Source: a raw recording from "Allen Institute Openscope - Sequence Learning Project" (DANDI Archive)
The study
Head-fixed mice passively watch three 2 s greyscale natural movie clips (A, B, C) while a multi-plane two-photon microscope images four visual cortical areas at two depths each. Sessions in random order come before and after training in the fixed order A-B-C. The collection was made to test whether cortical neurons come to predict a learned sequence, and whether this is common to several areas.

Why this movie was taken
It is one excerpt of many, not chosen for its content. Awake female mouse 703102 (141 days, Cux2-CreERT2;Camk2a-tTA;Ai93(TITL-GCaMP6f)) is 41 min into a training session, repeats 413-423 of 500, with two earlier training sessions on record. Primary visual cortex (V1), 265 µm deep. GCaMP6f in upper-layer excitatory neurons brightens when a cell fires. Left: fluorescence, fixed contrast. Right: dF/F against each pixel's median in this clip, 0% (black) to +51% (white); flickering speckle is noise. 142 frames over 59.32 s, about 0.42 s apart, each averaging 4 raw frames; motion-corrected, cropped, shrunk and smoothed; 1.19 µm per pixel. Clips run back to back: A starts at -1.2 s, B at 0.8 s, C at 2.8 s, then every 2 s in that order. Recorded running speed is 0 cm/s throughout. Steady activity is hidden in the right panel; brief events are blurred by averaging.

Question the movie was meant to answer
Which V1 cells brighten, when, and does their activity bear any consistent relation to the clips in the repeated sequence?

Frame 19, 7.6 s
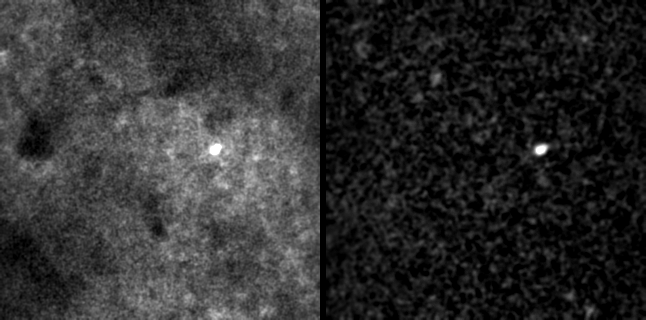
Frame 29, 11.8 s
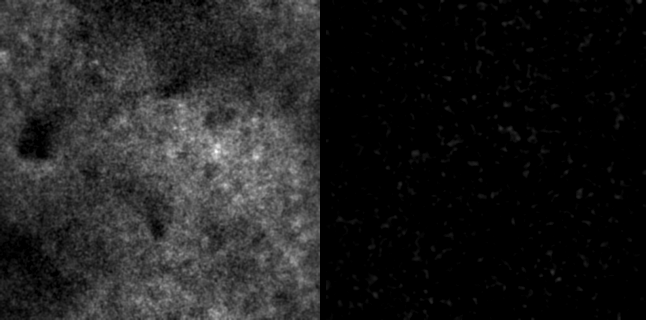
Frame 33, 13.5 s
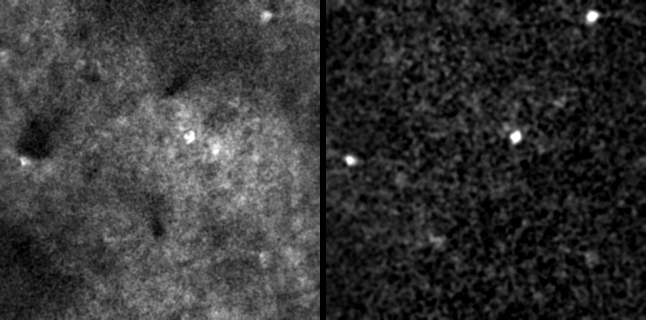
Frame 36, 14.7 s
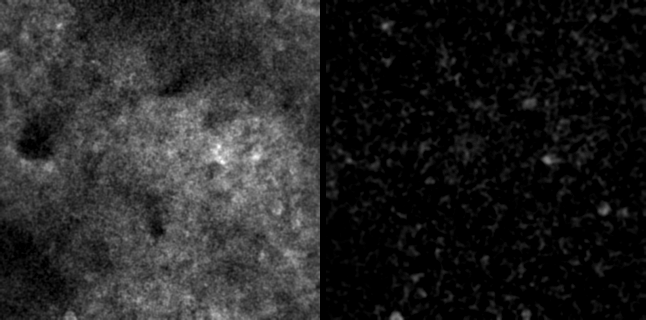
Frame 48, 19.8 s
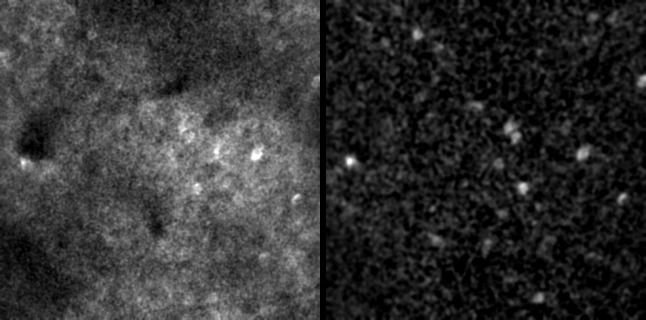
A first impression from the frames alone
One member of a tight four-source cluster fires in each of six successive Cs, with the role passing between neighbours. Frames and notes: the cluster is active in C at 3.4 s (first source), 10.1, 15.6 and 21.5 s (second), and about 28 and 33.7 s (third). A fourth member fires at 5.0 and 7.6 s outside C. The notes treated this as one C cell being interrupted. At cluster level C drive is unbroken for six cycles, then stops. Inference: neighbours may share tuning or input (clonal or recurrent), with adaptation or inhibition deciding which one fires. Alternatives are chance in an active patch, or small axial shifts revealing different overlapping somata. Two members are resolved side by side at 10.1 s, so they are not all one cell jumping.

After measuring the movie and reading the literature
Four touching neurons cover six C clips by turns
In a mouse watching three film clips over and over, three of four touching brain cells between them lit up in six of the ten showings of the third clip, all six in a row and one cell at a time, but one minute is too short to tell whether the cells share a task or this was luck.

The first reader saw one member of a tight group of V1 cells fire in each of six successive C clips, and inferred that neighbours share the response and take turns. The tests that would settle this, all 500 repeats and a depth estimate, cannot be run here, and the test for mutual exclusion came out against it.

The sequence itself is real. Four fixed, soma-sized sources sit 10.6-12.2 µm apart. In 6 of 10 Cs, the first six, one source gives the main response: S1 once, then S2 three times, then S3 twice, at 0.39-0.57 dF/F over local surroundings; the last four Cs get none. Image shifts stay within 0.35 pixel, so this is not one cell being moved. It is not strictly one cell per C, because S4 is still bright in the second.

Shared tuning is weakly supported. Only S2 behaves like a C cell; S3 fires as strongly in A, S4 fires in A and B, and S1 answers one C. Neighbours in this field are not alike across cycles at 15-25 µm and only marginally at 8-15 µm. Nor do they avoid each other: at 15-25 µm they share 14 cycles against 12.0 expected; of three other movies two lie above expectation and one below on few events. Random placement of these C responses avoids overlap in 23-29% of cases.

Chance is likely but not comfortable. Loose searches find a run of six somewhere in 22% of time-shifted and 37% of position-shuffled fields. A strict search for exclusive handoffs in separate, tight groups finds this cluster, 1 of 3 groups, where shuffling gives a hit in 0.4% of fields (5.1% for looser groups), and shifting whole cycles in 2.9-4.4%. That search was designed after seeing the cluster. In the other fixed-order movies it finds 1 of 11 groups, a weaker and less cleanly resolved case.

Processing did not create the four sources, but it limits the claim. Averaging four raw frames can hide brief events in members called silent, the median baseline hides steady firing, and the excerpt holds 10 of 500 Cs. Slow axial drift remains possible, since S4's baseline falls about 11%.

The likeliest account, by inference, is sparse and variable movie responses falling into a run. The nearest opened paper, PMC7018721, reports changing sets of cells carrying one natural image across trials. What is new is one run in one cluster; competition, lineage and wiring are untested.

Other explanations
1. Shared C drive among neighbours, with or without competition: about 18% (with competition or adaptation deciding who fires: about 10%). For: 6 of 10 Cs in a row, strict tests above, weak local tuning similarity in print (PMC4974656). Against: 3 of 4 sources are not C-selective here; tuning across different cycles is alike only marginally at 8-15 µm (0.05±0.03) and not at 15-25 µm (-0.03±0.02); no field-wide exclusion: at 15-25 µm co-active cycles are 14 observed against 12.0 expected in this movie, and 1.75, 1.38 and 0.68 times expected in the other three fixed-order movies. The 0.68 (5 against 7.4) points the other way but is tiny; ratios at 9-15 µm (1.7-2.7) are inflated by bleed-through and cannot reveal exclusion.
2. Slow axial drift bringing somata in and out of focus: about 15%. For: order S1/S4, S2, S3, then silence; S4 baseline falls 11%, S1 4%. Against: in-plane shift at most 0.35 px, whole-field baseline maps stable, S2 and S3 baselines not progressively lost. Not excluded without depth data; it would not explain clip timing.
3. One or two cells displaced by motion: about 1%. Centroids 10-17 µm apart against shifts under 0.5 µm; S2 and S4 are active side by side at 9.7 s.
4. Bleed-through or neuropil: about 1% for the six main responses (0.39-0.57 after ring subtraction); likely for S1's small bumps while S4 fires.

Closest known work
Nearest: PMC7018721 (Yoshida & Ohki 2020; opened, passages). Same: a natural image drives few V1 cells, and which of them respond changes from trial to trial while the image stays represented. Differs: static images; population decoding; the passages read do not treat touching neighbours or successive repeats. What is left as new is only this one run in one cluster of four.
PMC8397750 (Xia et al. 2021; opened, passages): movie responses are sparse episodes with stable timing and variable gain; over weeks, no spatial analysis in the passages read.
PMC8397766 (Marks & Goard 2021; opened, passages): movie responses drift over weeks and vary over trials.
PMC4974656 (Ringach et al. 2016; opened, passages): weak local clustering of tuning, length constant about 38 µm; gratings, no turn-taking.
PMC7618320 (tuned PV inhibition; not opened, abstract): a possible substrate for competition, untested here.
PMC5133762 (clonal cells preferentially connected; not opened, abstract): lineage is untested here.

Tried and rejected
NMF with four and five components gave the same four sources. A 7.5 px spacing merged S4 into S3, replaced by 6.5 px. The first draft leaned on loose look-elsewhere tests (22%, 37%) and called the interpretation unsupported; the strict tests make chance less comfortable, so this was changed to cannot tell. The first draft also said that no near-pair co-activity ratio was below 1; at 15-25 µm one of four movies is (0.68). The other three fixed-order movies differ in the loose test: 0 of 94 groups (p=1), 1 of 321 (p=0.45), 5 of 102 (p=0.036, three of the five from one cell with a seven-cycle run).

